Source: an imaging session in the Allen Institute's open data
# When the mouse rests, the input layer of visual cortex breaks into bursts

Layer 4 of primary visual cortex (V1) is the main entry point for signals from the eye, so one might expect it to follow the screen faithfully. In this mouse it did so while the animal ran. But whenever the mouse settled into a long rest, the cells at that depth began to light up together every two seconds or so, whether the screen showed a pattern or a moment of plain grey. Cells above and below, and cells in the neighbouring visual area, were far less synchronised.

The bursts turned out to do surprisingly little harm to the visual signal. The same session also shows a familiar pattern suppressing more cells than it excites at rest, a tenth of the cells climbing when that pattern fails to appear, and a single brief stimulus leaving a trace for tens of seconds.

## The circuit and the experiment

The thalamus relays retinal signals mainly to layer 4 of V1. From there they pass to layers 2/3 and 5 and on to higher areas, including the adjacent lateromedial area (LM).

A four-month-old male mouse, head-fixed on a disc, watched a screen for 73 minutes with no task. Its neurons, excitatory and inhibitory alike, carried the calcium indicator jGCaMP8s, concentrated in their cell bodies. A two-photon microscope followed 2,101 cells about 9.5 times a second, at four depths in V1 (61, 167, 325 and 432 µm) and four in LM (50, 150, 300 and 408 µm). I call the densely packed, small cells at 325 µm in V1 layer 4, on depth and appearance alone. Activity is given as ΔF/F, the percentage rise in fluorescence above baseline.

In the main "oddball" block, one drifting grating appeared for 0.37 s every 0.7 s for 27 minutes. Occasionally it was rotated by 45° or 90°, frozen or omitted, 35 times each. "Mixed" blocks before and after showed 14 directions in random order at the same rhythm, with occasional blanks and frozen gratings. Then came a fast stream of gratings, the familiar grating at irregular intervals, a replay of grating motion, a noise film shown twice and small patches for mapping receptive fields.

The ordinary visual properties were all present. Tuned responses began about 0.1 s after stimulus onset. Of all cells, 77% distinguished grating directions, 49% had a detectable receptive field and 93% repeated their response to the film.

The mouse ran for half the session, at a median 25 cm/s, with brief pauses. It also took four long rests of 1 to 12 minutes, in which the pupil shrank to roughly 60% of its running diameter. Below, "rest" means more than 20 s since the last step.

## Layer 4 bursts at rest

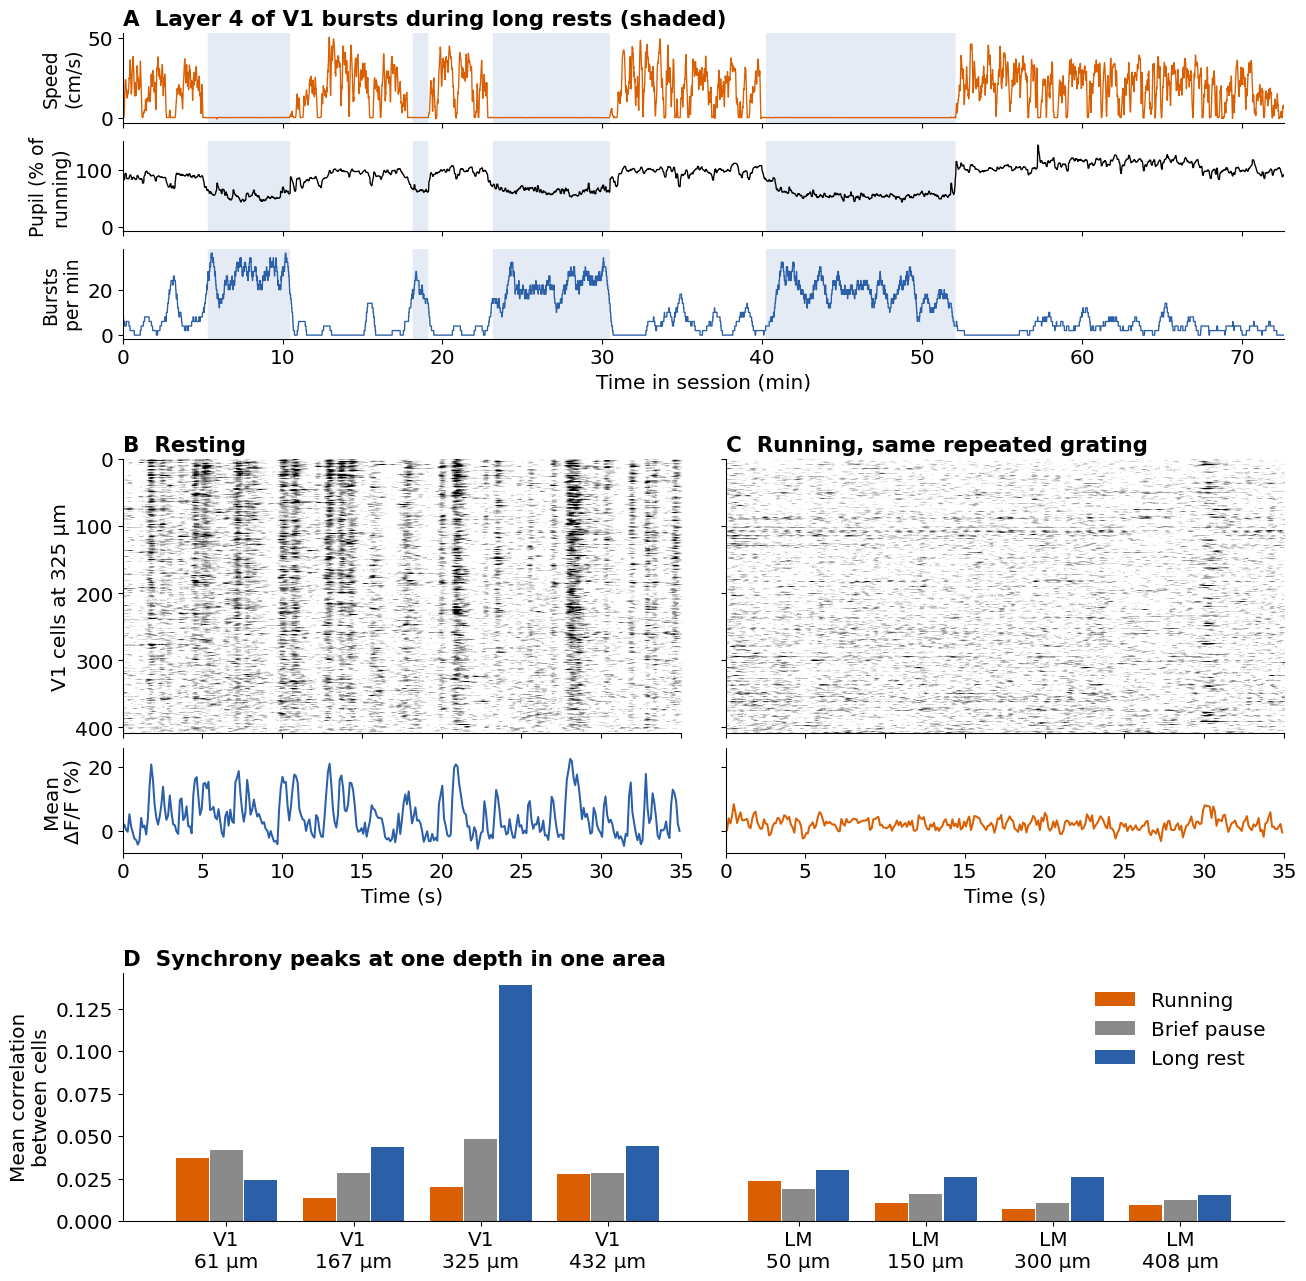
A burst here is a sharp peak in which the average of all 408 layer 4 cells exceeds 10% ΔF/F. With the same grating repeating on the screen, the layer produced 23 bursts a minute at rest, 5.6 in brief pauses and 0.7 during running (panels A to C). Varied gratings and the film raised the running figure to about six, probably through ordinary visual responses. The typical burst at rest reached 15%, lasted 0.45 s at half height and followed the previous one by 2.1 s, with irregular spacing. Bursting took 20 to 40 s of stillness to reach its full rate, and it ended abruptly. The last half-minutes of the four rests held 43 bursts, and the half-minutes that followed held only a handful.

The synchrony was concentrated at one depth (panel D). With the average stimulus response set aside, the correlation between pairs of layer 4 cells rose sevenfold, from 0.02 in running to 0.14 at rest. No other plane exceeded 0.045. Cells at 167 µm in V1 and 300 µm in LM followed the bursts at about half the amplitude, and cells at 432 µm in V1 at a fifth. In the deepest LM plane, 13% of cells dimmed during them.

Nearly every layer 4 cell took part on average, although a single burst lifted only about 22% clearly above their own quiet range. Cells kept their roles: the pattern of strong and weak participants correlated at 0.83 between the first rest and the last. That pattern resembled the response to none of the 14 gratings, with correlations between −0.14 and 0.13.

The stimulus shaped the timing of bursts, but no grating had to be on the screen. In the irregular block they came 29 times a minute during longer stretches of grey, against 16 during and just after gratings. The screen never stayed grey for more than 4 s, however, so an after-effect of the gratings may contribute. Brain movement is an unlikely cause, since the disc was still and cell bodies brightened twice as much as the tissue around them. With that surrounding glow fully subtracted, 90% of cells still took part, and pair correlations at rest were halved but remained eight times their running value.

Electrode recordings have shown that V1 in immobile mice develops a 3–6 Hz rhythm that is strongest in layer 4 and vanishes with movement (Senzai and colleagues, Neuron, 2019). Other work links pupil size to the activity of noradrenaline and acetylcholine fibres in cortex (Reimer and colleagues, Nature Communications, 2016). My guess is that as these modulators wane, the loop between thalamus and layer 4 begins to generate its own volleys. Consistent with a link to arousal, the pupil narrowed by a further 2% or so in the second after a burst. The imaging is too slow to tell whether the bursts contain that faster rhythm, and it cannot tell drowsiness from light sleep.

## The visual signal rides on top of the bursts

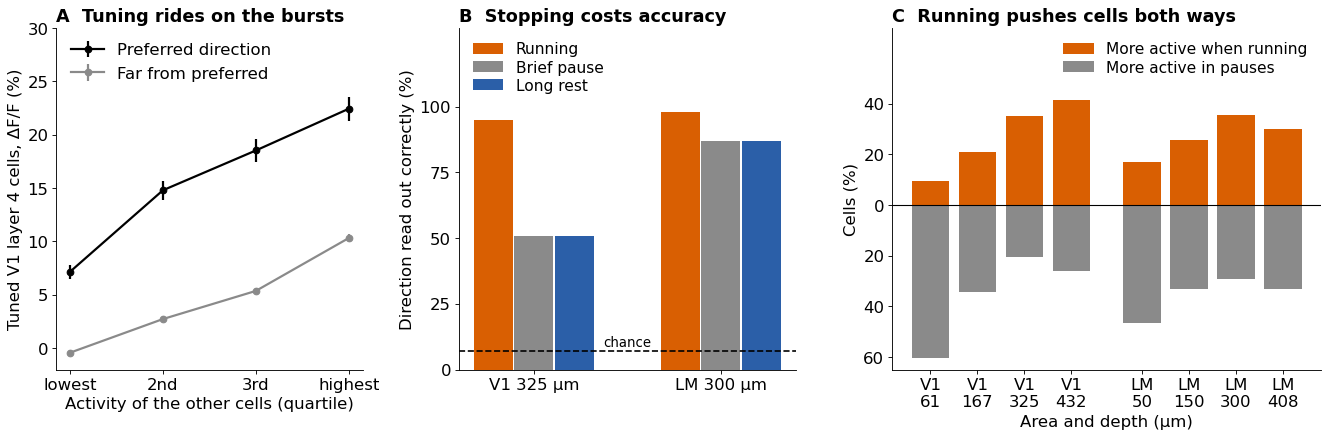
Large internal events ought to drown out a stimulus. The fast stream of gratings, most of which fell in a rest, allowed a test. As the other cells of layer 4 went from their quietest to their most active quarter of trials, 51 strongly tuned cells rose from 7% to 22% ΔF/F for their preferred direction. For directions far from it they rose from about zero to 10% (panel A). The difference, which carries the information, held at 12 to 13 points over the upper three quarters. It shrank to 8 points only when the layer was quietest.

The population told the same story. On held-out trials, layer 4 identified which of 14 directions was showing 58% of the time during bursts and 55% outside them, where chance is 7%. In the quietest quarter of trials it managed only 43%. Activity just before a grating made no clear difference.

What did matter was whether the mouse was moving (panel B). In the mixed blocks, with equal numbers of moving and stationary trials, layer 4 identified the direction 95% of the time during running and 51% during stillness. The loss was already present in brief pauses, when bursts were much rarer. Nor was it peculiar to layer 4: V1 fell from over 90% to about 55% at 167 µm and to about 65% at 432 µm. LM at 300 µm fell only from 98% to 87%. Yet tuned responses shrank in both areas, by about 60% in layer 4 and 45% in that LM plane, so LM probably owes much of its resilience to starting with signals twice as large.

Stopping therefore seems to have two separate effects: a quick, widespread weakening of tuned responses and a slow slide into bursting. Shared fluctuations in visual cortex are known to have both additive and multiplicative parts (Lin and colleagues, Neuron, 2015). These bursts behaved mostly like an added offset, which a downstream neuron could cancel by comparing differently tuned inputs.

## Running changes which cells are active

Averaged over all cells, activity in the oddball block was 4.1% ΔF/F during both running and rest, although this measure discounts slow changes and the cells' raw brightness was about 5% higher in running. Individual cells were far from indifferent. Compared with nearby pauses, running raised the activity of 30% of cells and lowered that of 31%, typically by 3 to 4 points. Each cell's preference was fairly stable, correlating at 0.65 between the earlier and later halves of the active periods.

The balance shifted with depth (panel C above). In V1, running excited 10% of the most superficial cells, then 21%, 35% and 42% at successive depths. It suppressed 60% of the most superficial V1 cells and 47% of their LM counterparts. This surface suppression is the least secure part, because both figures fell to just under 40% with the surrounding glow fully subtracted.

Within layer 4, a cell's share in the bursts said nothing about whether it preferred running to pausing (correlation −0.01). This again suggests two mechanisms. A plausible one for the fast effect is that running recruits some inhibitory neurons while silencing others, so that a cell's fate depends on which of them contact it. The indicator does not reveal cell types, so this is a guess.

## Very few cells ignore the screen

Only 63 cells, 3%, failed the tests for a response to gratings, patches and the film, and even most of these flickered faintly in time with the repeated grating. None lay in V1 layer 4 or at 300 µm in LM. Half lay in the two most superficial planes, which held just 8% of all cells. Most were simply hard to measure: 44 were among the quarter of cells with the weakest signals.

Eleven, however, had strong signals, and eight of these were active at least three times as often at rest as during running. Only 8% of equally clear, visually responsive cells had that preference. Because the film and patches were shown while the mouse mostly ran, these few cells may have been switched off when they were best tested. An apparently non-visual cell may be a cell observed in the wrong state.

## At rest, a familiar grating suppresses more cells than it excites

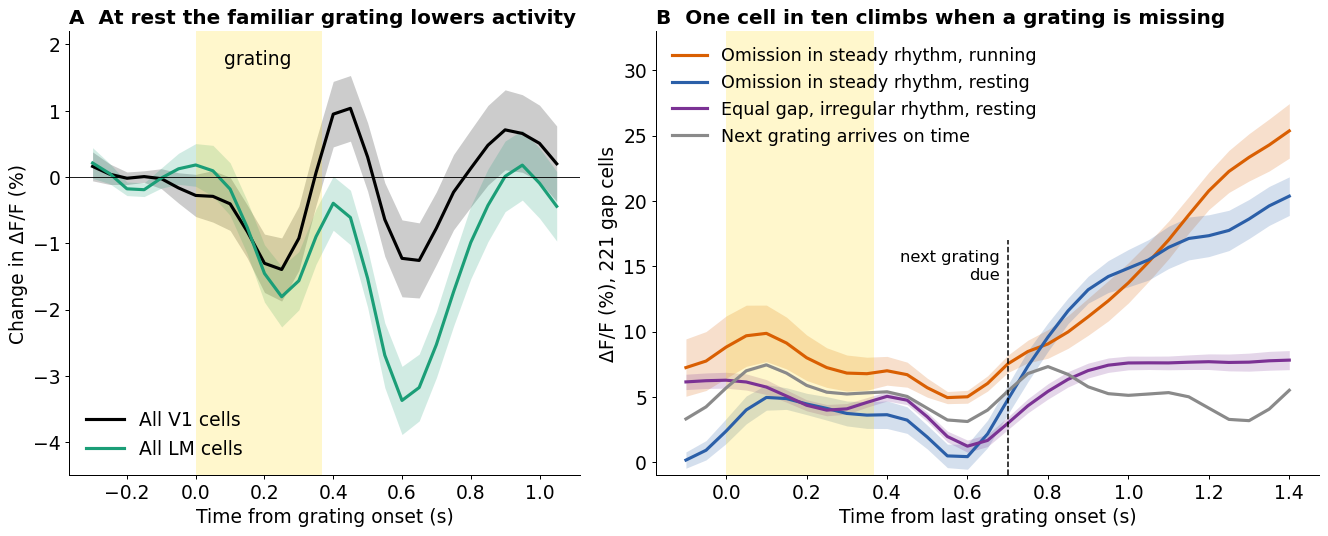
By the irregular block, the mouse had seen the same grating more than 2,000 times and was resting. When the grating appeared after at least 0.7 s of grey, it suppressed 34% of cells and excited 13%. With the surrounding glow fully subtracted, the figures were 27% and 14%.

Behavioural state, more than familiarity, seems to tip this balance. While the mouse ran in the second mixed block, the same, already familiar grating excited 14% of cells and suppressed 5% compared with a blank, much like the other directions (17% and 6%). In the oddball block it held average activity 3 points below the level during an omission at rest, but made no measurable difference during running.

The suppression at rest came in two waves, one about 0.25 s after the grating appeared and another about 0.25 s after it vanished (panel A; shaded bands show standard errors). The second was deeper in LM, 3.4 points against 1.3 in V1. Activity recovered within a further 0.3 s on an unchanging grey screen, so screen light leaking into the microscope cannot explain that dip.

A calcium signal can only dip if there is ongoing activity to remove. The resting cortex was thus busy on a blank screen, and each change in the image interrupted it. The likely mechanism is a broad wave of inhibition at every transition, which only well-tuned cells overcome.

## One cell in ten climbs when a grating is missing

In the mixed blocks, 221 cells (11%) were clearly more active after a blank than after a grating. These "gap cells" occurred in every plane but were commonest in V1 layer 4, at 18% against 5 to 12% elsewhere. They behaved the same way in the oddball block, which played no part in choosing them. After an omission they climbed to 21% ΔF/F, against 5% when the grating came on time (panel B above). They did so both while running (23%) and at rest (19%).

Is this a signal that a prediction has failed? Several facts suggest something simpler. The climb started as a rebound from the dip after the previous grating, slightly before the next was due, and continued smoothly until a grating ended it. The cells climbed about as far in the mixed blocks, where the timing of a grating could be expected but its direction could not. And 53% of them were suppressed by the familiar grating, against 32% of other cells. They look like cells released from inhibition. Context does matter for some cells, though: a partly overlapping set chosen in the oddball block reached 21% on held-out omissions there but only 13% in the mixed blocks.

The climb was also not automatic. In the irregular block, where long gaps were common, the same length of grey after the same grating took the gap cells to only 8% on average. Cells tuned to the grating responded about as strongly as during earlier rests, so the stimulus was still getting through. The missing rhythm is one possible cause, but that block also fell in the longest rest, with the eyelids somewhat narrowed. The climb there grew with pupil size (rank correlation 0.39). In the block's last 40 s, when pupil and eyelids opened slightly, it reached 16% with no steady rhythm at all.

Other work has found that visual cortical firing ramps through omissions without a break at the expected time (Nitzan and Buzsáki, Science Advances, 2025). Inhibitory VIP neurons are known to be suppressed by familiar images and to ramp when one is omitted (Garrett and colleagues, eLife, 2020). Some gap cells may be VIP neurons, but 18% of layer 4 is too many for that sparse class. My guess is a rebound that fades in the drowsiest stretches of rest and may also depend on recent stimulation.

## One oddball leaves a trace for tens of seconds

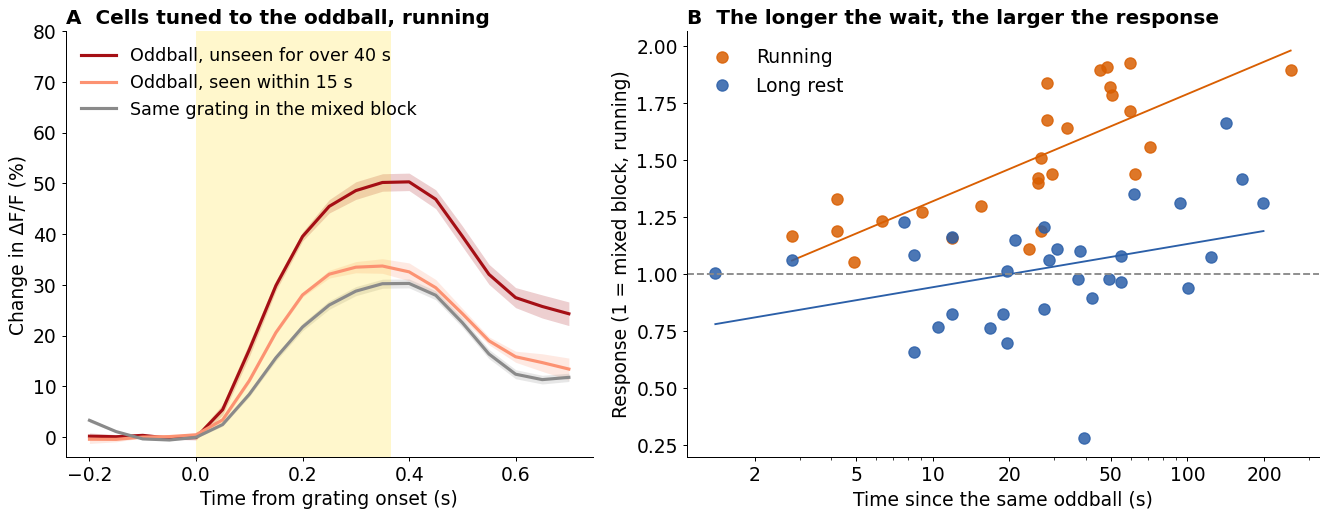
The classic oddball result was present. During running, cells tuned to the repeated grating gave 56% of their mixed-block response. The 126 cells tuned to the rotated gratings gave 149% of theirs, at similar running speed and pupil size. Such an excess is usually called deviance detection. Electrode work in V1 places it mainly in layers 2/3 (Gallimore and colleagues, 2023 preprint, PMC10153128). Here, with both areas pooled, the excess was roughly 40 to 60% at every depth from 150 µm down, though each depth supplied only a few dozen cells.

The size of the excess depended strongly on when that particular oddball had last appeared. Within 15 s of its last showing, the response was 1.2 times the mixed-block value. After 15 to 40 s it was 1.45 times, and after more than 40 s it was 1.8 times. Across the 26 running trials the rank correlation was 0.80, and it stayed above 0.6 after allowing for speed, pupil size and time in the session. Time since the other rotated grating had no such effect. A grating lasting a third of a second thus left a specific trace that survived dozens of intervening stimuli.

The trace was clear in LM (correlation 0.67) and also appeared in V1, where its strength depended on which tuned cells were counted (0.3 to 0.7). It was weaker at rest (0.38 over 31 trials), where only the 90° oddball showed it.

Slow adaptation could account for much of the apparent deviance detection. In the mixed blocks similar orientations recur every few seconds, so the comparison response is itself probably adapted. Indeed, gratings in the first seconds of the session evoked about 1.4 times the usual mixed-block response, with no rule to violate. Against this reading, mixed-block responses did not keep growing when one exact orientation stayed away for longer, and even recently seen oddballs kept a 20% advantage. Slowly recovering synapses and a running estimate of how rare each stimulus is would both fit these data.

## What to take away

This is one session in one mouse, with four long rests and few oddballs in each state. Within those limits, it shows a cortex with a good deal of activity of its own. At rest that activity gathers into bursts centred on V1's input layer, a familiar stimulus interrupts it, and tuned signals pass through on top. What a cell does with a grating depends on whether the mouse is moving now, how long it has been still, and what it saw in the past minute.

